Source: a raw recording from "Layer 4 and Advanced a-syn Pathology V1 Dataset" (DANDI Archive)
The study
Alpha-synuclein preformed fibrils, which seed Lewy-like aggregates, were injected into mouse primary visual cortex (V1), and neuronal calcium was imaged there in live mice months later.

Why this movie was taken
It is one of many runs collected to follow layer 4 activity 3-6 months after injection; nobody chose it for what it shows. Mouse 1303 (Scnn1a-Cre:GCaMP8s), 5 months after injection, session DG03; the file does not say whether it received fibrils or was a control. DG is read as drifting gratings; stimulus times are not stored. Two-photon imaging of GCaMP8s, mainly in layer 4 excitatory neurons; it brightens when they fire and does not label aggregates. Left: fluorescence, fixed contrast. Right: rise above baseline (dF/F against each pixel's 30th percentile in this clip), 0% black to +76% white; fine speckle is noise, embossed edges are tissue motion. Raw rate 10 Hz; 4 raw frames averaged per movie frame, 150 frames, 0 to 59.6 s, an excerpt (raw frames 66-665 of 1500). Frames rigidly aligned and smoothed; bleaching not corrected. Scale not recorded; the picture may be rotated or mirrored.

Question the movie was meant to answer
Which labelled cells, if any, change in brightness during the run, when, where, and do they change together or separately?

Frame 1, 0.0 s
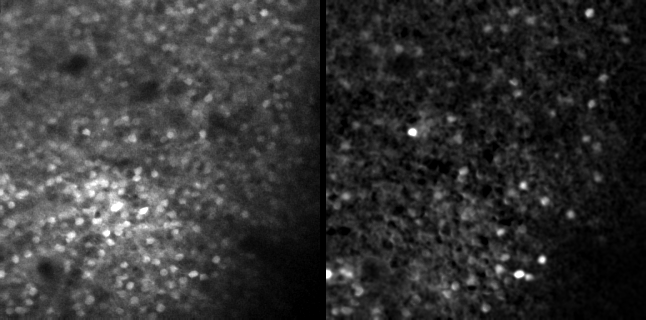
Layer 4 excitatory neurons of mouse V1 fill this field as densely packed cell bodies in a haze of labelled neurites; the rounded dark gaps among them are probably blood vessels. In healthy V1, these cells receive visual input from the thalamus, amplify it through connections with one another, and pass it mainly to layer 2/3, while local inhibition helps keep firing sparse. Each burst of spikes opens voltage-gated calcium channels, and calcium binding makes GCaMP8s brighten quickly, then fade over a few hundred milliseconds or longer as calcium is cleared. Raw brightness, highest in one patch of cells, also depends on expression and optics, so the rise above baseline is the better guide to activity.

The run asks whether these neurons fire together or separately, probably while gratings drift. Misfolded alpha-synuclein can disturb presynaptic release and excitability, but this animal's treatment is unknown and aggregates are unlabelled.

At this moment the network is sparsely active. One isolated neuron and a few toward the lower margin are far above baseline, a scattering of others is modestly raised, and most of the population, including much of the brightest patch, sits near baseline. The active cells lie among quiet neighbours, which argues against a field-wide synchronous event now. One frame cannot show whether they are rising or decaying, or whether a stimulus is on.

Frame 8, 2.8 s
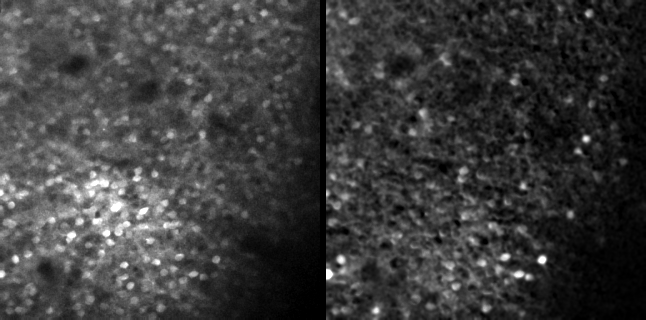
Layer 4 neurons are taking turns rather than firing as one population. The isolated neuron that led at the start dims progressively from about 0.8 s and is only modestly raised by 2.8 s. That suggests its firing has stopped or slowed while pumps and exchangers clear calcium; a fade this long probably follows a burst rather than a single spike.

Meanwhile, a neuron near the lower-left vessel-like gap switches on by 1.6 s and stays bright, and one on the opposite side brightens around 2.4 to 2.8 s. One cell in the brightest patch flares only briefly near 0.4 s. The lower-margin pair stays high throughout, as does a neuron cut by the field's lower-left edge, which holds near the display ceiling; those cells probably keep firing.

Such separate timing fits neurons with different inputs or tuning, but without stimulus times, spontaneous firing is equally possible. The haze rises across the field to a high at 2.8 s, most in the lower half. The tissue stays in focus meanwhile, so calcium in the neurites between cells is the likelier source.

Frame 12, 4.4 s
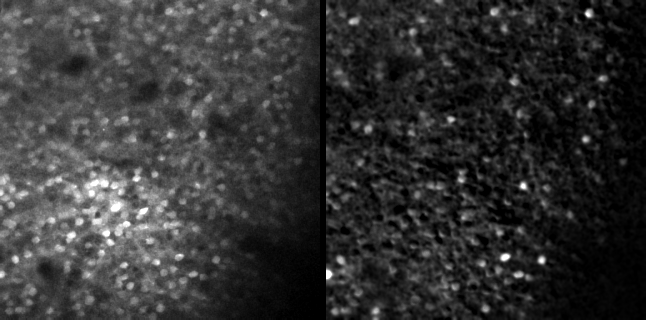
Layer 4 activity is still being handed from cell to cell. The clearest case is two near neighbours in the lower field. One flares at 3.2 s and fades over roughly the next second, while the other dips slightly, then climbs to its brightest at 4.4 s. Tissue motion or a field-wide brightness change would be unlikely to drive adjacent cells in opposite directions, so they probably fire at different times, through different inputs or tuning. The pair beside them weakens, suggesting reduced firing and calcium clearance.

Another neuron, to the right of the brightest patch, rises at 3.2 s and stays raised. Several scattered cells in the upper field brighten from about 3.6 to 4.4 s. Their loose overlap could reflect shared input, but motion peaks around 3.6 to 4.0 s, so a small focus shift may contribute.

The lower-field haze falls as those cells rise. If it was neurite activity, that activity has subsided, but motion leaves this unresolved.

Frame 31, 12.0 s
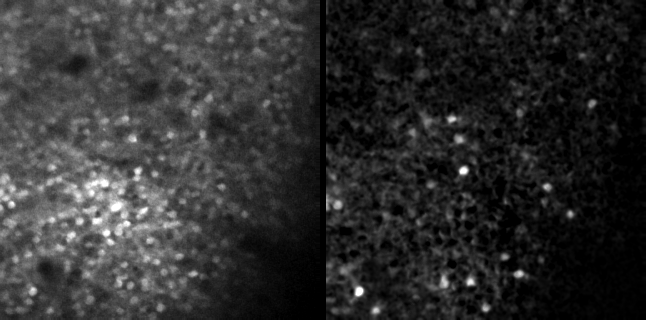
Layer 4 activity keeps passing between individual neurons, and the finest separation is between immediate neighbours. Just above the brightest patch, the lower of two apparently touching cells flares at 5.6 s and weakens by 6.8 s; its partner rises modestly around 8.4 s, then jumps and dominates at 10.8 and 12.0 s. In the lower field, the cell leading at 4.4 s stays high to 6.8 s. The brighter cell of the pair beside it, active at the start, fires again from 7.2 to 9.6 s, and the first returns strongly at 10.0 s as that one falls. Such reversals suggest separate bursts, probably from different inputs or tuning; a few swaps cannot establish mutual inhibition.

At 10.8 s, the lower-field haze rises with two bright cells that remain raised after it falls, while a neuron near the lower-left vessel-like gap brightens further by 12.0 s. Local neurite activity could contribute, but the tissue loses focus from about 9.2 to 10.4 s, most at 10.0 s, when cell bodies drop below baseline and blur. The quieter upper field just afterwards is therefore not secure evidence of reduced firing.

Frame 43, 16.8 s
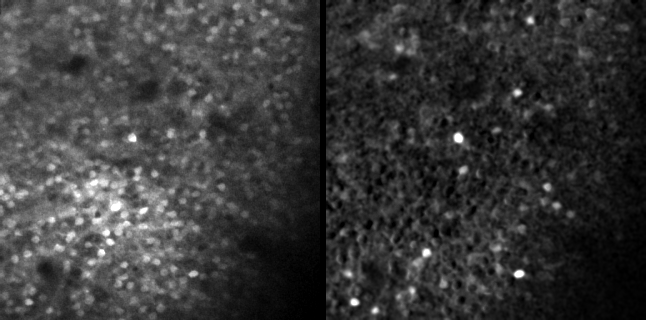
Layer 4 passes its strongest activity to a different set of neurons, some newly active and some returning. Of the touching pair, the lower cell rejoins its partner by 12.8 s, so they can be active together. By 14.4 s only the upper one clearly stands out, and it then weakens. This overlap argues against strict alternation or strong mutual inhibition.

A neuron above them and one far away in the lower field both climb from 14.4 to 16.0 s and stay high. The lower-field one is the pair cell that led at the start and again from 7.2 to 9.6 s, so this is a repeat burst. Shared input or similar tuning could explain the co-rise, but one may be chance. Near the lower-left vessel-like gap, the leading cell fades by about 14.4 s and a neighbour takes over by 16.0 s; another neuron in the lower field flares at 16.8 s.

The tissue drifts out of focus around 13.6 to 15.2 s, so onsets there are uncertain. However, the strongest new signals persist in sharper frames, supporting real calcium entry. Some upper-field cells are active again, so the earlier quiet there did not last.

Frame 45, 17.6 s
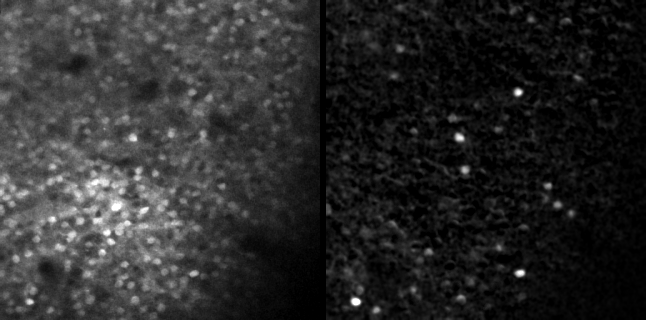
Layer 4 is between hand-offs: some neurons stop firing while others hold their signal, and no new strong cell appears, although one near the lower margin is starting to rise. The lower-field neuron that flared at 16.8 s drops sharply by 17.2 s and is faint by 17.6 s, as does a raised cell near the top of the field. Loss within about 0.8 s fits a brief burst followed by calcium clearance, with few further spikes.

Other neurons outlast it, including the takeover cell near the lower-left vessel-like gap, the lower-field co-riser and one in the upper field, so they probably keep firing. Both co-risers are just beginning to weaken, the one above the touching pair slightly faster, so they still look alike in timing.

The haze between cells also falls across the field, by roughly 8%, while the cell bodies stay in focus. Falling calcium in the surrounding neurites is the likelier cause. A slight shift of the tissue changes the edges and could exaggerate small declines, though not such selective ones.

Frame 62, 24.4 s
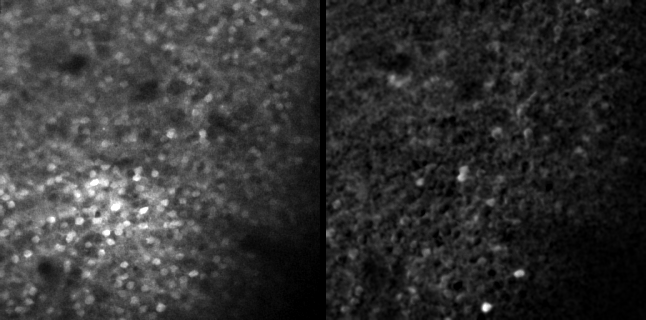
Layer 4 lets its previous active set fade, then a different group fires, twice, in step with rises of the whole field. The two co-risers and the bright upper-field neuron fade together from 17.6 to 20.0 s, as the takeover cell near the lower-left gap also weakens, consistent with firing slowing and calcium being cleared. The lower-margin neuron flares alone at 18.4 s. By 24.4 s the lower-field co-riser is bright again while its former partner stays quiet, so their coupling is weak.

At 20.8 s the touching pair, a small cluster beside it and another lower-margin neuron are raised together. They rise again from 24.0 s, when that lower-margin neuron becomes the strongest. Shared input or local recurrent excitation could explain the recurrence. At 22.4 s, in the lull between, the lower-field cell that led at 4.4 and 10.0 s flares alone.

Cells and haze fall together at 18.8 to 20.0 and 22.8 to 23.6 s. The cell bodies stay sharp, and the haze falls more than they do, so defocus or dimmer illumination is unlikely; neurite calcium probably drops. Field-wide highs at 16.8, 20.8 and 24.4 s are about 4 s apart, which hints at a paced drive such as repeated gratings.

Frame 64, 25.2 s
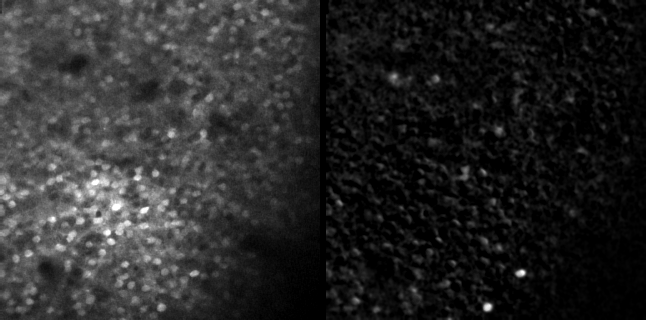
The group of layer 4 neurons that was raised together at 24.4 s now comes apart. The touching pair and the cluster member beside it fade over 0.8 s, while the lower-margin neuron peaks at 24.8 s and stays near that level. They may have shared a trigger, but their firing does not last equally long, so the recurrence is weaker evidence for a tightly coupled group. The lower-field co-riser meanwhile climbs to its brightest at 24.8 s, probably through spiking that adds calcium faster than it is cleared, and has begun to dim by 25.2 s.

Beneath the upper-left vessel-like gap, one neuron stays raised and a neighbour, already modestly raised at 24.4 s, stands out as a compact cell by 25.2 s.

The haze drops by about 8% across the field, and probably takes part of the pair's apparent signal with it. The edges are embossed by a slight tissue shift, but the cell bodies remain in focus, so a decline of neurite calcium after the 24.4 s rise is likelier than a focus change. The two lower-field neurons remain high through it, which supports real, selective activity there.

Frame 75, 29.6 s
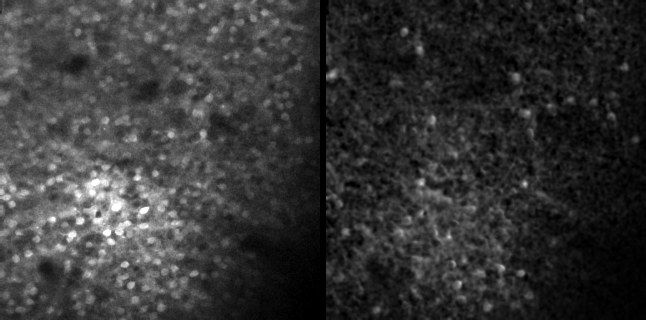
Layer 4's leading neurons separate further, then brief flares appear in other cells. The lower-margin neuron fades gradually from 26.0 s, probably as firing slows. The lower-field co-riser instead drops to faint by 26.8 s, recovers strongly at 28.0 to 28.8 s, and dims again by 29.6 s. Its return while surrounding haze is low at 28.0 s supports a second burst rather than slow decay from the first.

A neuron at the field's left edge builds to a peak around 28.8 s and then weakens. Two cells near the central-right vessel-like gap rise at 28.4 s, and one cell in the brightest patch follows abruptly at 28.8 s; by 29.6 s the patch cell is lost in the haze and the other two are weaker. This could reflect shared input or chance overlap, but most neighbours do not join.

At 28.4 s the haze rises more in the upper field, and at 29.6 s more in the lower. A focus or illumination change would not readily shift between regions like this while cells stay sharp, so successive activation of neurites in different parts of the field is likelier. The new rise comes about 4 s after the one at 24.4 s.

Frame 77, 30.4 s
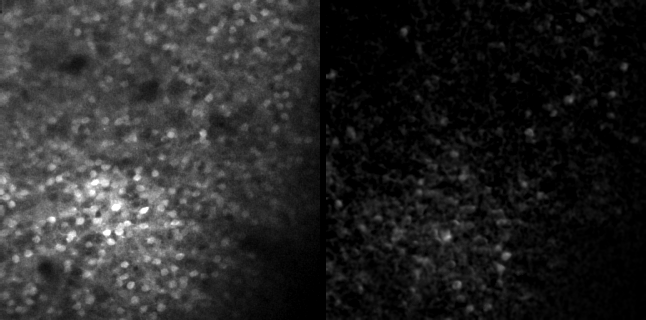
Layer 4 becomes quieter overall, but two neurons in and just beyond the brightest patch move the other way. At the patch's lower edge, one cell strengthens from a small signal at 29.6 s to a bright spot at 30.0 s and stays raised at 30.4 s, as expected if a short burst brings calcium in faster than it is cleared. Farther into the lower field, the cell that led at 4.4 and 10.0 s is barely raised at 30.0 s and distinct by 30.4 s. The neighbour just below it weakens meanwhile, another sign that nearby cells fire at separate times.

The touching pair and several upper-field cells fade, probably as firing slows, although a few cells near the right side remain raised. Haze and most cells also fall together, but not evenly: the upper field reaches baseline while the lower field keeps some haze. The tissue remains in focus. An ebb of neurite activity that outlasts longest below fits this better than a focus or brightness change, and the falling background probably exaggerates the fades of individual cells.

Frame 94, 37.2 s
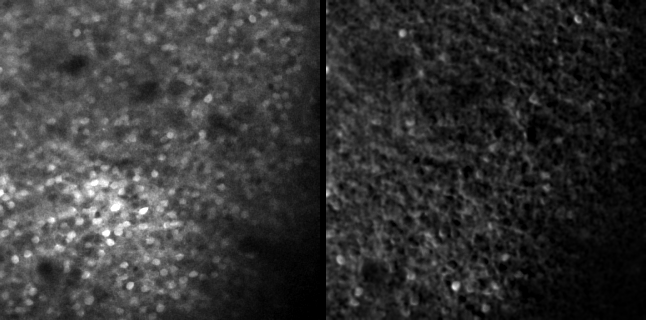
Layer 4 hands its strongest activity from the upper field to the lower. A neuron above the upper-left vessel-like gap, faint at 31.6 s, climbs from 32.0 s and flares strongly at 32.8 s. Two cells below it brighten with it but are weak by 33.6 s, while it stays raised to 37.2 s. A shared trigger is possible, but the neuron probably keeps firing after the others stop.

The patch-edge cell from 30.4 s has faded by 31.6 s, supporting a short burst. The second riser, farther into the lower field, fires strongly at 34.4 s against a quiet background and then fades; the neighbour that was the lower-field co-riser becomes modestly raised at 34.8 s, as the flare wanes. The patch cell from 28.8 s is active again around 35.6 s. By 36.0 to 37.2 s, other lower-field cells lead, including two near the lower-left gap.

The haze rises field-wide at 32.0 s, about 4 s after the previous high, and again in a sharp jump at 37.2 s. Cell bodies stay in focus at both, so broad neurite activity is likelier than a focus shift. Recurring gratings could drive it; arousal or movement could add to it.

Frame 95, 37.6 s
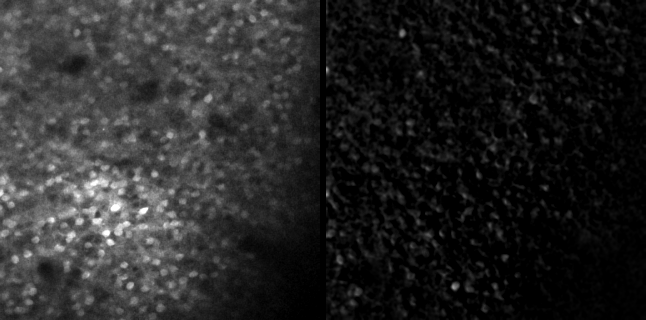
Layer 4 loses most of the field-wide rise of 37.2 s within 0.4 s, while a few neurons hold their calcium signal. Haze and most cell bodies fall together to near baseline. GCaMP8s is fast enough for a brief burst of neurite activity to fade this quickly, and the cell bodies are as sharp after the fall as before it, so loss of focus is unlikely. The haze also falls proportionately more than the contrast of the cells, as expected if calcium drops in the neurites between them rather than if the illumination dims. The short duration also makes a sustained arousal response less likely.

The leading lower-field neuron and the one above the upper-left vessel-like gap still stand out, somewhat dimmer, so both probably keep firing or still hold calcium from recent spikes. The two cells flanking the lower-left gap weaken more, the one on its right nearly merging with the background. Their firing may be slowing, but the general darkening could account for much of this. No new strong cell appears, so this is not a clear hand-off.

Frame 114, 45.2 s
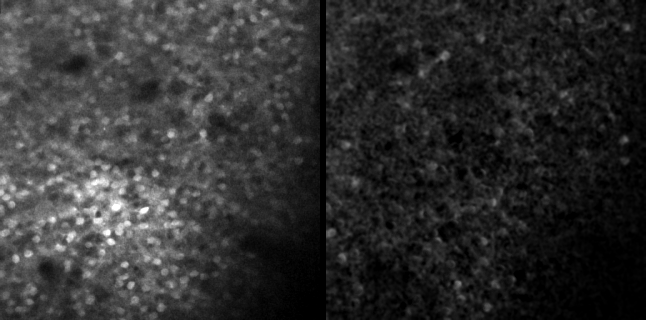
Layer 4 passes through a mostly quiet stretch in which only a few neurons signal clearly, interrupted by one brief field-wide rise. The neuron above the upper-left vessel-like gap fades by 38.8 s, as expected once firing stops and calcium is cleared. The lower-field leader also drops, is modestly raised again around 40.4 to 41.2 s, suggesting renewed spiking, and then declines.

The clearest event is in an isolated neuron near the right edge: weakly raised at 41.6 s, it peaks at 42.4 s, is fading at 42.8 s and is faint by 44.0 s. Its neighbours stay dark, so this is probably its own short burst.

Most other cells and haze sit below baseline from 38.8 to 40.0 s and from 42.4 to 44.8 s, but rise together at 40.4 s. The cell bodies stay in focus through these swings, so neurite calcium probably drives them, although slow bleaching may lower the troughs.

At 45.2 s haze returns field-wide, continuing the spacing of about 4 to 5 s, and a thin process links two bright spots beside the upper-left gap. It may be a dendrite meeting its cell body, but a small tissue shift at this frame leaves that uncertain.

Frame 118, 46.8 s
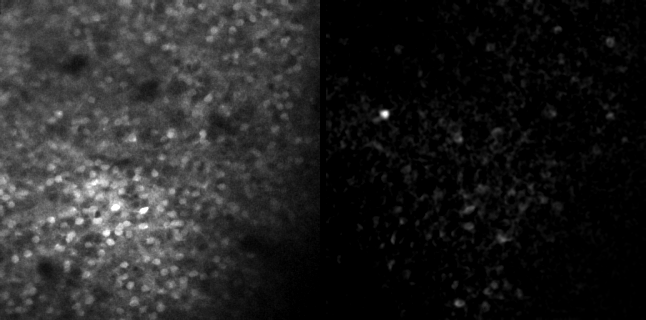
One layer 4 neuron below the upper-left vessel-like gap fires strongly while its surroundings do not. It is weakly raised at 46.0 s, far above baseline by 46.4 s, and stays there at 46.8 s. This fast rise and hold suggest a burst, perhaps with continued spiking, bringing in calcium faster than it is cleared. A fainter spot touching it rises at 46.0 s but does not follow it up; this could be a neighbour or part of the same cell.

The haze falls at 45.6 s, returns around dark cell bodies by 46.0 to 46.4 s, then collapses at 46.8 s, most completely on the left. Slight tissue motion alters the edges, but the cell pattern is kept through the collapse, so fading neurite calcium is likelier than lost focus. The bright neuron holds through the drop, so its signal is its own. Two cells right of the brightest patch and one near the lower margin stay only modestly raised.

The thin process beside the upper-left gap loses its link by 45.6 s and is gone by 46.0 s, leaving its identity as a dendrite unconfirmed.

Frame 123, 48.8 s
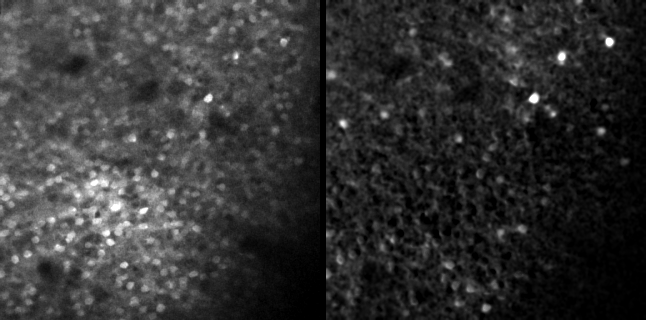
Layer 4 produces its clearest joint activation so far: three separated upper-field neurons switch on together. All three rise from near baseline between 47.2 and 47.6 s, the one just above the central-right vessel-like gap leading and the two toward the upper-right corner weaker. All three are strong by 48.0 s and stay high to 48.8 s, so they probably keep spiking. Shared thalamic drive, perhaps from a grating onset, or recurrent excitation could recruit them, but chance remains possible from one episode.

Other cells join on their own schedules. One left of the central-right gap peaks by 48.4 s and fades, while one at the left edge climbs through 48.8 s. The neuron below the upper-left gap falls from 47.2 s and is only modestly raised by 47.6 s, as expected when firing slows and calcium clears.

Haze first rises mainly around the new trio, about 6% at 48.0 s while most of the field stays near baseline, so neurites there are probably active with the cells. By 48.8 s it has spread to the lower field, around cell bodies that remain in focus, so the spread is probably neurite activity too.

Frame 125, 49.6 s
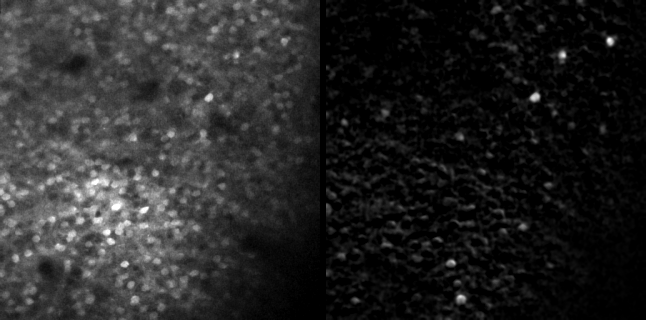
The upper-field trio of layer 4 neurons begins to dim, while two neurons near the lower margin become prominent. All three trio cells are still strong at 49.2 s and weaker by 49.6 s, though the one above the central-right vessel-like gap remains prominent. Their firing is probably slowing as calcium is cleared. A joint decline would fit a shared input that has ended, but the surrounding tissue darkens too, so their synchrony is not secure here.

The left-edge cell loses much of its signal by 49.2 s, which suggests its burst was shorter. In the lower field, one neuron is only a smeared arc at 49.2 s but compact and clearly raised at 49.6 s, and another above it stands out again. Both gain against the general fall, favouring real calcium entry, although strong embossing leaves their onset times uncertain.

Haze falls by about 8% field-wide, including around the trio. The tissue jumps slightly between these frames, which explains the embossing, but a small sideways shift cannot darken the whole field. The neurite activity that rose with the trio has probably ebbed.

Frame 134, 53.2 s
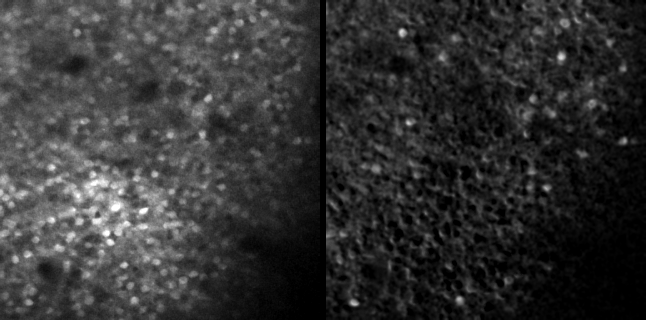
The upper-field trio stops firing together, and a new scattered set of layer 4 neurons takes over. All three still stand out at 51.2 s, when nearly everything else is near or below baseline, but are weak by 52.8 s although the haze has partly returned. That makes their shared decline more securely calcium clearance after firing slows. At 53.2 s only the middle one clearly rebounds, probably from renewed spiking, so whatever recruited them at 48.0 s did not bind them tightly.

The lower-margin neuron fades more slowly and stays raised, while the cell above it is nearly lost by 50.8 s. From 52.0 s, a neuron above the upper-left vessel-like gap climbs steadily to a strong signal; a cell farther below that gap holds from 52.0 s, and a third peaks near 52.8 s. Cells at the lower left and right edge stand out by 53.2 s.

Haze then spreads around dark cell bodies to another field-wide high at 53.2 s, about 4.4 s after the last. Recurrence at this spacing fits a paced input acting on neurites better than chance focus shifts, though slight tissue motion blurs the edges here.

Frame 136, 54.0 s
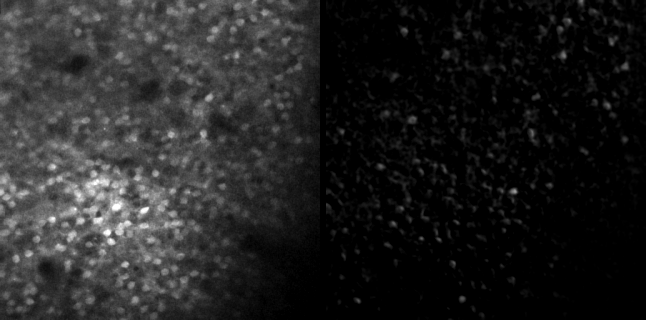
Layer 4 drops toward baseline across the field, but one neuron to the right of the brightest patch switches on against the trend. It is indistinct at 53.2 s, stands out at 53.6 s and remains the clearest cell at 54.0 s, though dimmer. Its rise while the haze is falling supports a short burst with real calcium entry, and its close neighbours do not join.

The lower-left cell loses nearly half its signal by 53.6 s and is faint by 54.0 s, so its burst was probably brief. A neuron just right of the upper-left vessel-like gap instead holds its level at 53.6 s. By 54.0 s this cell, the one above that gap, the rebounding middle trio cell and the right-edge cell have all faded sharply, while the cell farther below the gap and the lower-margin neuron keep modest signals.

Haze and quiet cells darken together by about 10%, as after earlier field-wide highs, so neurite activity has probably ebbed while firing slows. Some tissue motion changes the edges and may exaggerate the declines of single cells. A few cells remain active, so this is not a network-wide silence.

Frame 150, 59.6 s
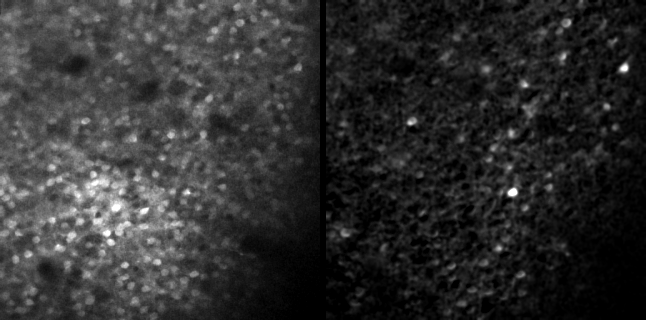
Layer 4 rebuilds scattered activity after a deep field-wide drop. Nearly all cells and haze lie below baseline from 54.4 s, lowest at 55.6 s and still low at 56.0 s. The cell bodies stay sharp, so this is probably a lull in neurite and cell calcium, deepened by any bleaching.

Several separated cells then brighten together. One above the middle upper-field gap rises from 56.4 s, and others at the left edge, near the right side and below the upper-left gap peak with it near 57.2 s, before they weaken at different rates. Haze rises first in the upper field. A shared input is possible, but most cells do not join.

Others follow separately. One left of the central-right gap peaks around 58.8 s and weakens. The neuron right of the brightest patch, last active at 53.6 to 54.0 s, is raised again by 56.8 s and strongest at 59.6 s, suggesting renewed spiking. A right-edge cell climbs from about 58.0 s, and the cell below the upper-left gap flares only at 59.6 s.

Over the excerpt, these neurons mostly change separately, while the surrounding haze rises and falls as a whole about every 4 s. None of this reveals treatment or an alpha-synuclein effect.

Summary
Layer 4 excitatory neurons of V1 normally receive thalamic visual input, amplify it recurrently and relay it mainly to layer 2/3, while inhibition keeps firing sparse. Here, a few scattered neurons signal strongly at any moment, and the active set keeps changing. The isolated leader at 0.0 s fades by 2.8 s. Neighbouring lower-field cells trade prominence between 3.2 and 10.8 s, and a partly new set leads by 16.0 to 17.6 s. Small groups overlap at 20.8 and 24.4 s, then separate. Few cells stand out in the lulls, such as 38.8 to 40.0 and 42.4 to 44.8 s, although single neurons flare in them, at 22.4, 34.4 and 42.4 s. Three upper-field neurons switch on together by 48.0 s and weaken by 52.8 s, separated cells peak together near 57.2 s, and different cells lead at 59.6 s. Rises lasting about a second or more probably reflect bursts or continued spiking, and fades reflect slower firing and calcium clearance. From about 16 s the haze between cells swings by 10 to 20%, about every 4 s. Focus is kept through these swings and the haze changes more than cell contrast, so calcium in labelled neurites is the likeliest source. True focus loss is confined to about 9.2 to 10.4 and 13.6 to 15.2 s.

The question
Both happen. Individual neurons clearly brighten at different times across the field, mostly separately: the frames at 0.0, 17.6, 48.8 and 59.6 s show largely different leading cells among quiet neighbours, adjacent lower-field cells move in opposite directions from 3.2 to 4.4 s, and once the local background is removed, the average correlation between active cells is close to zero. Brief joint activity also occurs, most clearly in the upper-field trio from 48.0 to 48.8 s, of which only the middle cell rebounds at 53.2 s. Beneath this, the whole field rises and falls together, with highs near 16.8, 20.8, 24.4, 28.4 to 29.6, 32.0, 37.2, 40.4, 45.2, 48.8, 53.2 and 56.8 s and troughs such as 23.2, 39.6 and 55.6 s. A stimulus cycle of about 4 s would explain this, but locking to gratings cannot be proved without stimulus times, and any alpha-synuclein effect cannot be judged.

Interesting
1. The field-wide rhythm looks paced. Four of six runs compared, from three mice, carry a 4 s component that peaks at nearly the same point of the run clock; the other two do not match. In layer 2/3 of mouse V1, neuropil responds to moving gratings more reliably than neighbouring cell bodies (PMC5519560), so repeated gratings could drive it. The rhythm is secure, its cause probable. Stimulus times or blank periods would test it.

2. The upper-field trio fires together although its cells are well separated, and the haze around them rises first. They could share orientation tuning or thalamic drive. I am confident of the joint rise, but not of its cause, since it happened once. Tuning curves and shuffled correlations over the full run would test this.

3. One lower-field neuron fires repeatedly: at the start, at 7.2 to 9.6 s, at 15.2 to 18.0 s, and twice between 24.0 and 29.2 s, with a lower plateau from 11.6 s. It could be responding to a recurring preferred grating or be unusually excitable. Its position is constant across these bursts, so it is probably one cell. Aligning its trace to stimuli, with treatment and later aggregate staining, would separate these.

4. Most of the brightest cells in the bright patch keep high raw fluorescence while rising no more than about 40% above baseline, often with the haze; two reach about 50% in brief events. Strong expression is likely; steady firing or raised resting calcium is possible. Nuclear filling, calcium lifetime imaging or targeted recording could distinguish these.

